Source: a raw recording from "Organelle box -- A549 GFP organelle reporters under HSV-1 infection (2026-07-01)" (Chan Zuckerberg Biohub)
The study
Live A549 human lung adenocarcinoma cells, each well carrying one GFP-tagged organelle marker (NPM1, H2BC21, SLC3A2, ACTB, G3BP1 or CLTA), were left uninfected or given mCherry-tagged herpes simplex virus 1 (HSV-1) at MOI 3 and imaged on a spinning-disk confocal. The collection records organelle reporters alongside cell shape, DNA and viral signal.

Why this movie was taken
It is one of 16 infected fields for CLTA (well B6); 9 uninfected fields (well A6) are the controls. It was not selected for what it shows. Top left: GFP-CLTA, marking clathrin-coated vesicles, as a maximum projection that may not span the whole cell depth. Top right: label-free phase, one plane. Bottom left: the virus's mCherry, which fills infected cells, one plane. Bottom right: Hoechst (DNA), one plane. Seven frames, at 0, 3, 6, 9, 12, 15 and 18 h after virus was added; 0.351 µm per pixel. Cells can move, divide or detach unseen between frames. Fluorescence has fixed contrast and gamma 0.7, and the brightest parts can saturate. Bleaching, drift and focus are uncorrected. Fields of one well may overlap and are not independent replicates.

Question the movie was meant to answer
Do GFP-CLTA distribution, cell shape, nuclei and viral mCherry signal change over 18 h after virus addition, and if so when and in which cells?

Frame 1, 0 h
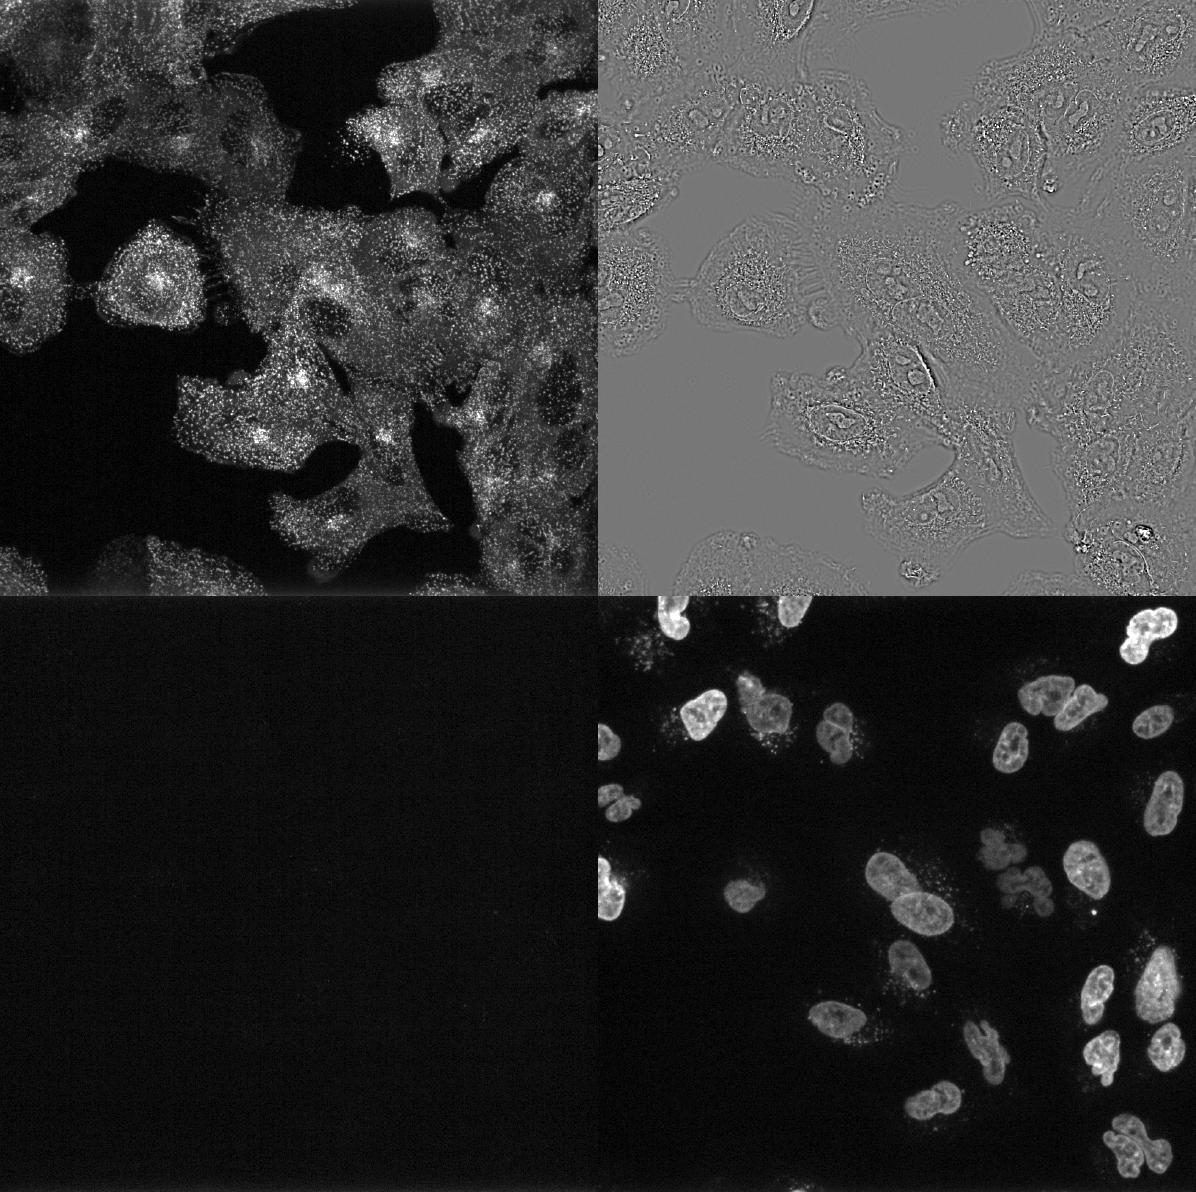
These A549 cells are running their normal clathrin traffic, with no sign yet of viral gene expression. Clathrin light chain A is part of the three-legged triskelia that assemble into coats, which bud cargo vesicles from the plasma membrane and from the trans-Golgi network and endosomes. GFP-CLTA shows both pools: scattered puncta across each spread cell, probably mostly surface pits and vesicles, and a dense cluster beside many nuclei, where Golgi and recycling endosomes usually gather. The projection merges depths, so it cannot assign single puncta to the surface.

The cells form flat, adherent islands with thin margins, and fine fibres tether some neighbours. Nucleoli are visible, and the nuclei are mostly oval with textured chromatin. Several are lobed or paired, so irregular nuclei here predate any viral effect. Faint Hoechst specks beside some nuclei are possibly dye held in acidic organelles.

HSV-1 is known to enter by fusion at the surface or after endocytosis, deliver its DNA to the nucleus, and later take its envelope from Golgi- or endosome-derived membranes. The experiment asks whether infection reorganizes clathrin, cell shape and nuclei. mCherry is at background, as expected before viral genes are expressed; its absence does not show which cells have already taken up virus.

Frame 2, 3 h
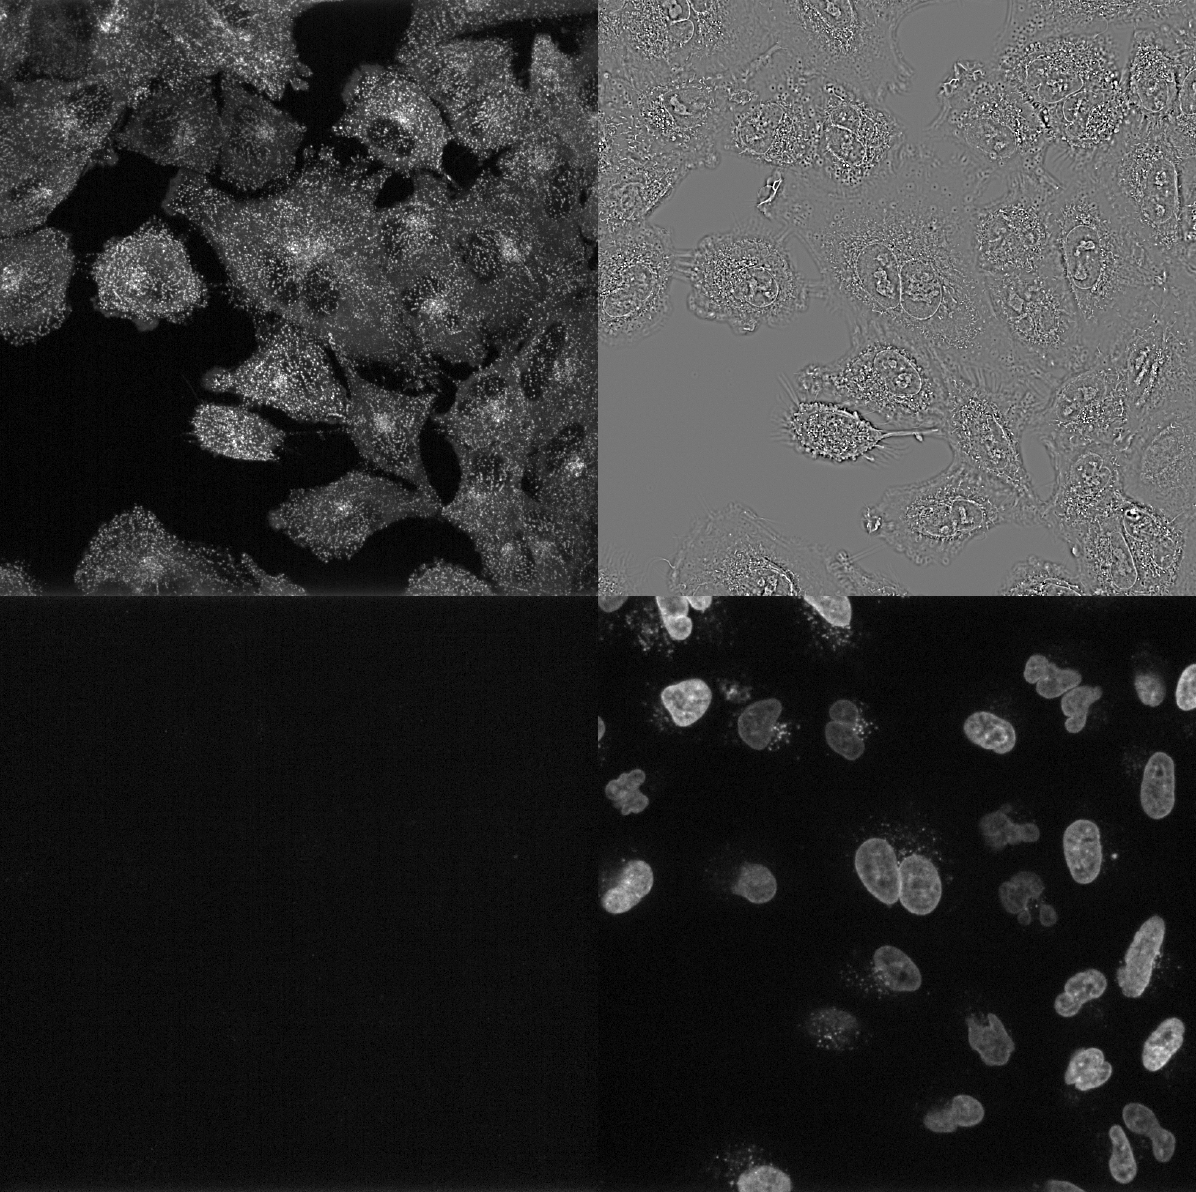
The cells keep crawling and trafficking clathrin, and viral mCherry is still at background, so no infection is detectable by this reporter. That doesn't rule out infection: HSV-1 immediate-early genes typically switch on within a few hours, while visible mCherry also depends on its promoter, accumulation and maturation.

One cell at the lower island edge has changed sharply. Its broad lamella has retracted, leaving a compact body with fine retraction fibres and a strand toward its neighbour, and its clathrin puncta are crowded together. Its nucleus is dim and blurred, with no condensed mitotic chromosomes, probably because the thicker cell lifted it out of the Hoechst plane. Early infection, stress or ordinary rear retraction could each explain this, since the island as a whole is still spreading slightly.

Most cells keep both clathrin pools, but their compact juxtanuclear clusters have weakened: by one contrast threshold they fall from 19 to 10. Uninfected fields hold or gain clusters over the same three hours, so bleaching alone is an unlikely cause. Golgi or endosomal membranes may be shifting before any reporter signal, though another infected field barely changes and focus may differ between wells. Lobed nuclei reshape without consistent chromatin change. The central paired nuclei, now side by side, appear to share one cell and one main clathrin cluster, suggesting a binucleate cell that predates infection.

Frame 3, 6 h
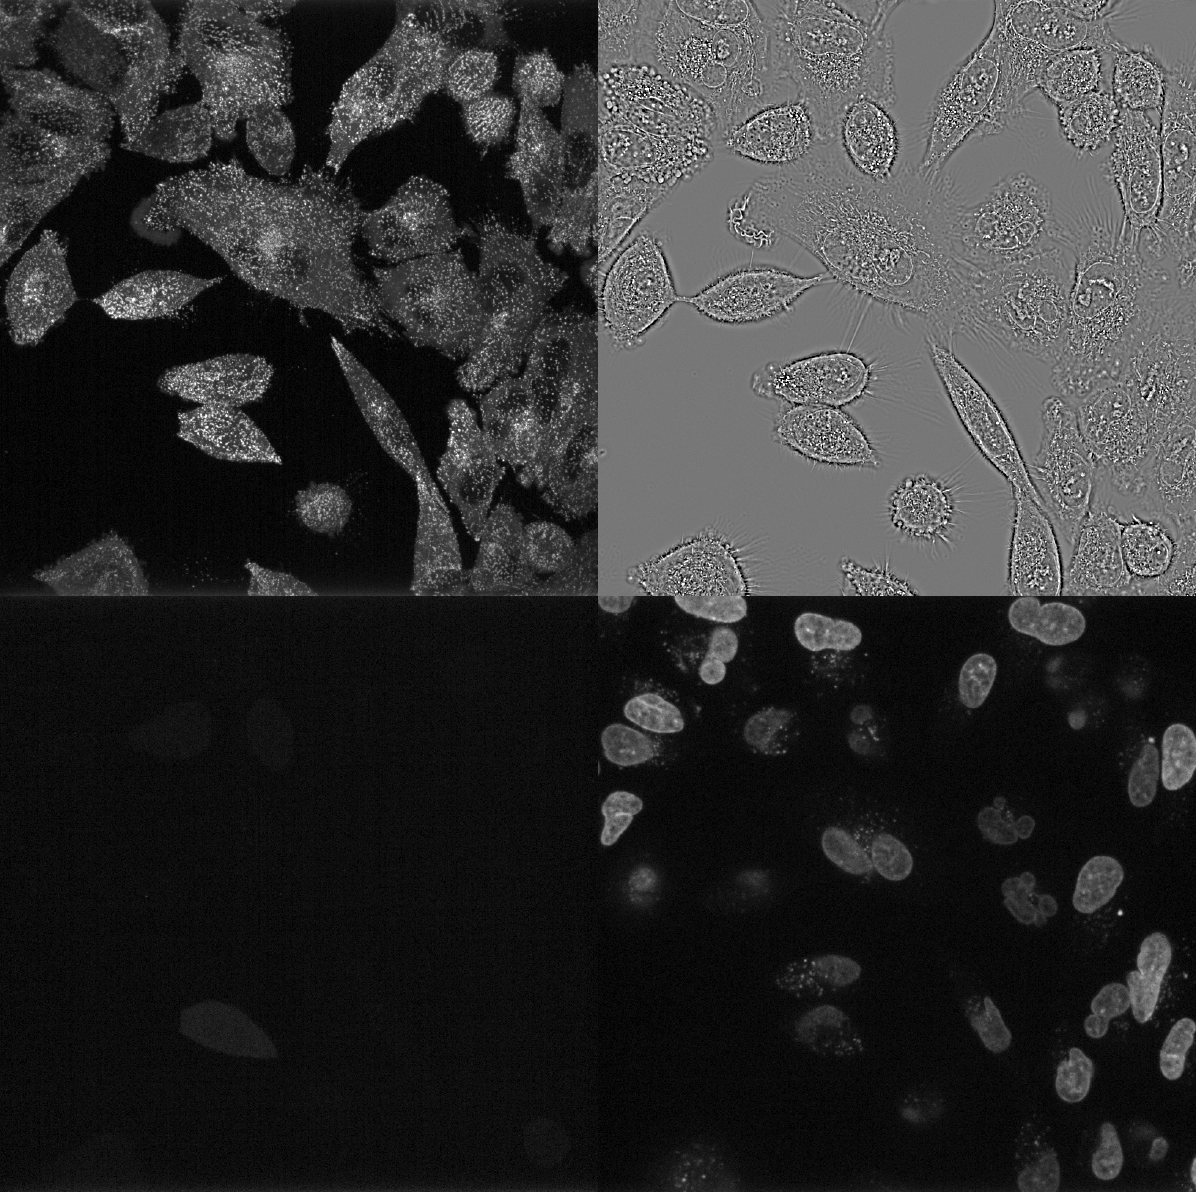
Infection becomes detectable as many cells pull in their edges. Viral mCherry first appears, still dim, in the cell that had already contracted by 3 h, so early infection now looks the likelier explanation for that retraction. It is barely above background in a few others: two compact cells bordering the central cell, a rounded one at the lower right and one at the lower edge.

Retraction is more widespread than mCherry. Cells along the gap are now spindle-shaped or round, held by retraction fibres, and cell cover falls from about 72% to 58% of the field. Uninfected fields gain cover over the same interval, so shared imaging stress is an unlikely cause. HSV-1 is known to round cells by remodelling the cytoskeleton and adhesions, so these may be infected cells below reporter threshold. Two broad cells at the upper left respond differently: they are studded with membrane blebs, which were absent at 3 h.

Contracted cells keep abundant clathrin puncta but mostly lack a distinct juxtanuclear cluster; this may be Golgi or endosome dispersal, or just crowding in projection. The central binucleate cell stays spread, mCherry-negative, and keeps a dimmer cluster. Nuclei in compact cells are dim and blurred, probably lifted from focus, so their chromatin can't be judged.

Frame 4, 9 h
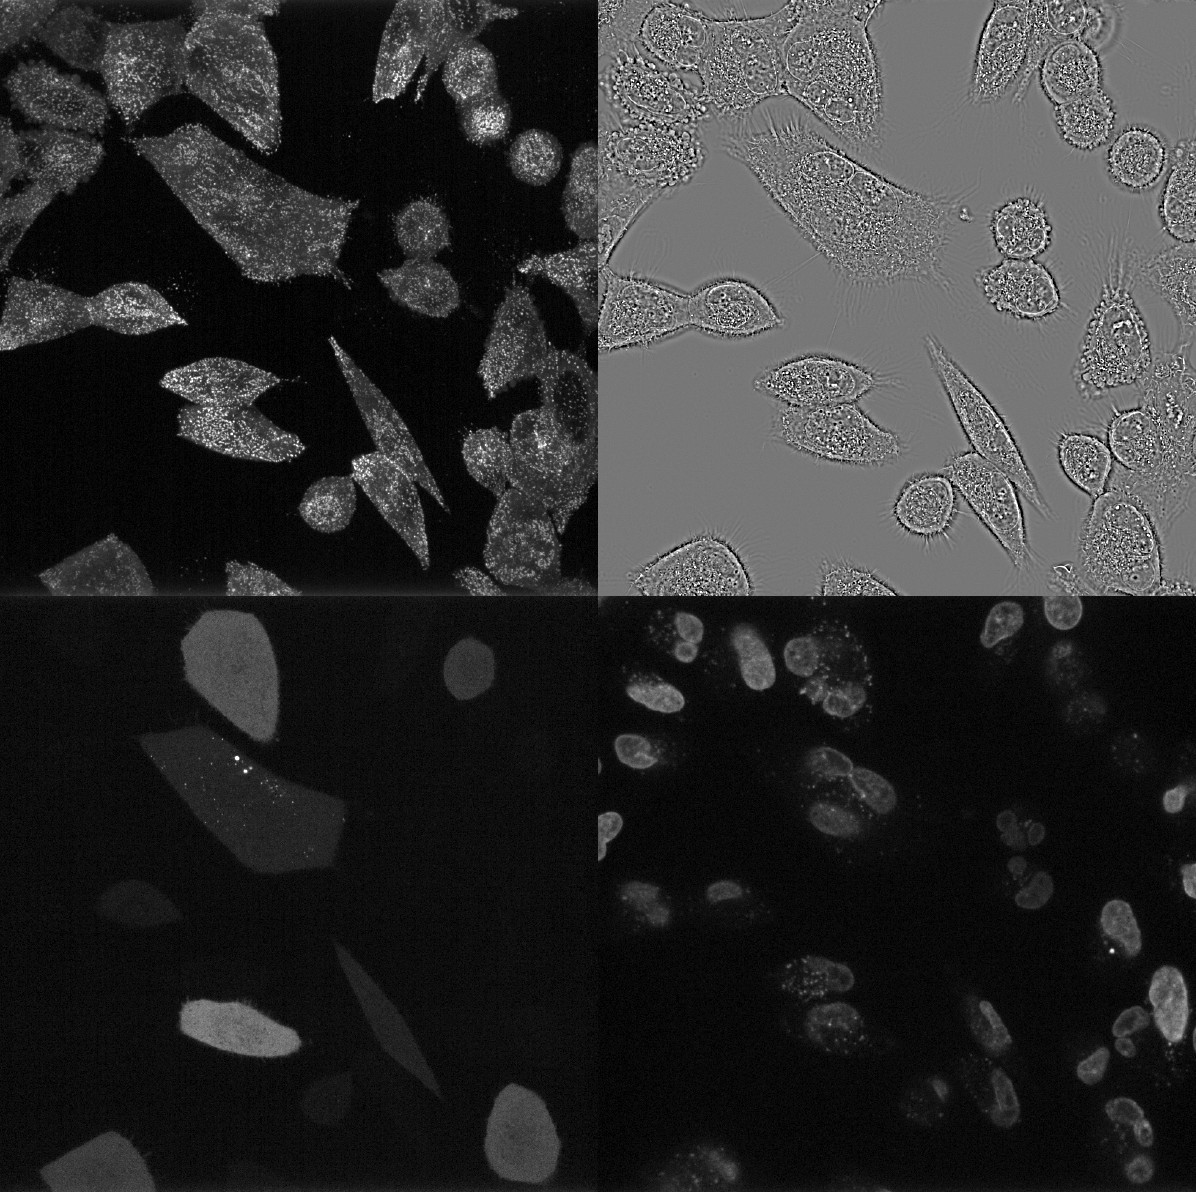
Viral gene expression is now established in a subset of cells, and the rearrangement around the central cell suggests that some have fused. At 6 h two compact, faintly positive cells bordered the central cell, which was negative and had two nuclei. Both have vanished as separate bodies; the central cell now has three nuclei within one mCherry-filled outline, and the upper cell, also newly positive, holds several nuclear profiles. Fusion explains this best, since HSV-1 glycoproteins can fuse cells, although fusion is usually rare in HSV-1 infection [PMC5962101]. Detachment or migration between frames remains possible.

The first mCherry-positive cell is the brightest; cells at the lower right and lower edge are also clear, and a spindle cell is weaker, so onset is staggered. Rounding spreads further, with cell cover down to about 43%. It still doesn't match the reporter: the compact neighbour touching the brightest cell is near background and the rounded mid-field pair are negative.

The central cell has lost its clathrin cluster while still spread, so crowding alone can't explain that loss. A mCherry-negative cell at the lower right keeps its cluster. Infection is probably dispersing Golgi or endosomal membranes, as HSV-1 does in epithelial lines [PMC5572415], although fusion itself could scatter them. The central cell's bright mCherry specks are unexplained, perhaps reporter in lysosomes.

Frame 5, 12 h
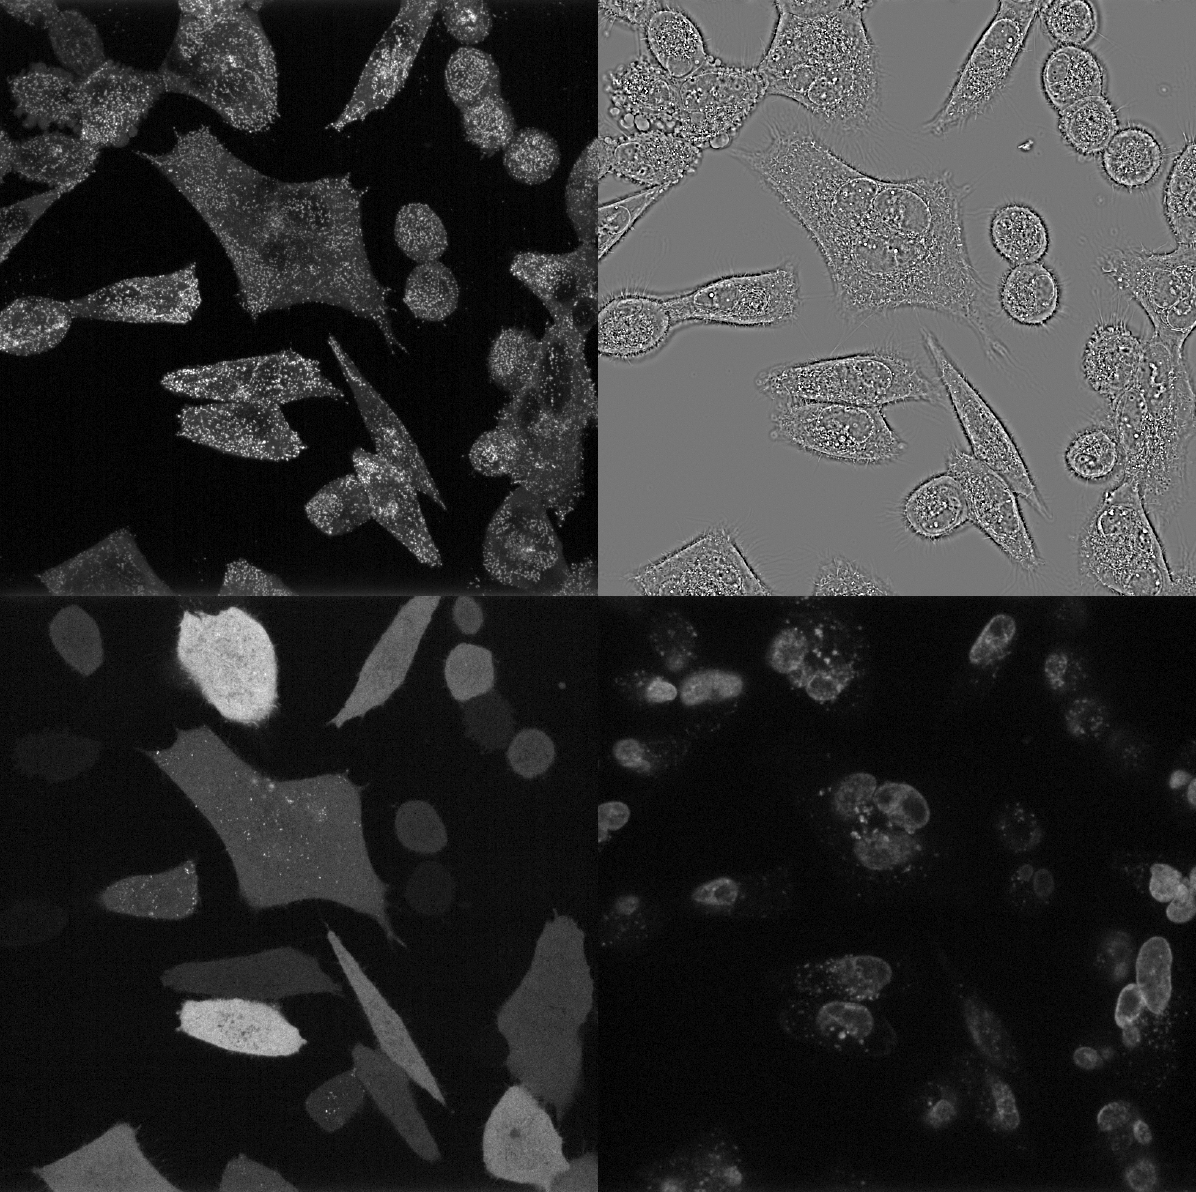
Viral gene expression has spread to most cells, and many that rounded before showing mCherry are now positive. The first positive cell's neighbour, the spindle cell's partners and most of the round cells at the upper right now carry signal, and one of the mid-field pair does so clearly. This supports early infection below reporter threshold as a cause of their retraction, though second-round infection remains possible. Net retraction has paused, with cell cover unchanged since 9 h.

The central cell is still spread, even extending a new process, so mCherry and rounding aren't tightly coupled. Its three nuclei now cluster together within largely even mCherry. A second likely fusion appears at the lower right: at 9 h a compact cell with its own outline and clathrin cluster lay against a spread neighbour, both mCherry-negative. Now that border is gone, the cluster has dispersed, and even mCherry fills one mass with several nuclei. Shared cytoplasm fits this best, though seven frames cannot show the merger itself.

The central cell's clathrin remains scattered, yet a strongly positive lower-right cell has a bright juxtanuclear patch, so dispersal is not universal. Several nuclei have brighter rims than interiors. HSV-1 replication compartments are known to push chromatin outward [PMC6832731], but focus could contribute. The blebbing at the upper left, present since 6 h, now includes larger blebs, suggesting continuing stress.

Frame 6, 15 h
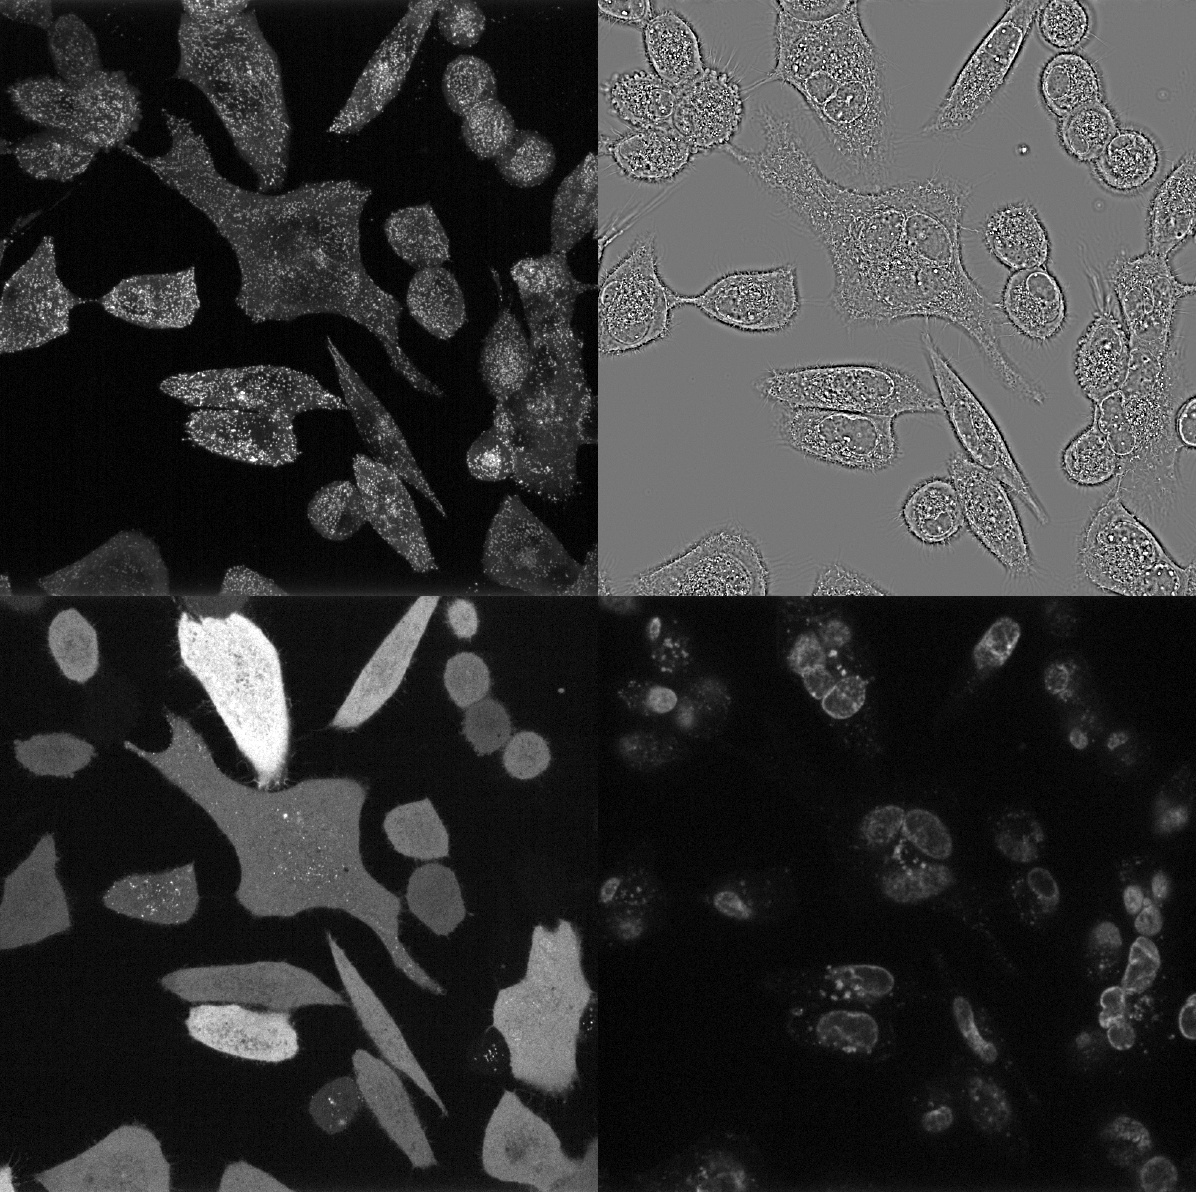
Viral gene expression is catching up across the field. The late starters, including the third rounded cell at the upper right and the lower of the mid-field pair, are now clearly mCherry-positive, and the multinucleate lower-right mass has brightened about threefold. Onset is therefore staggered: two upper-left cells and an elongated one along the mass remain at or near background. A small round cell beside the mass carries bright mCherry specks over a weak diffuse signal while its juxtanuclear clathrin patch stays compact.

Rounding is not a one-way step. The round cell at the left edge has respread while gaining mCherry, and the upper cell has elongated to meet the central cell, so infected cells can still remodel adhesions. The large upper-left blebs have shrunk to a fine fringe, so the blebbing there was not rapidly fatal.

More nuclei show smooth interiors with sharp outlines in phase, matching Hoechst-bright rims. Agreement between the two contrasts strengthens the case for chromatin pushed outward by replication compartments.

The strongly positive lower-right cell's clathrin patch has weakened, from nearly three times to about twice the cell's typical signal, suggesting delayed dispersal. Its mCherry has levelled off while the mass beside it is still rising, so cells are also staggered in when they approach a plateau.

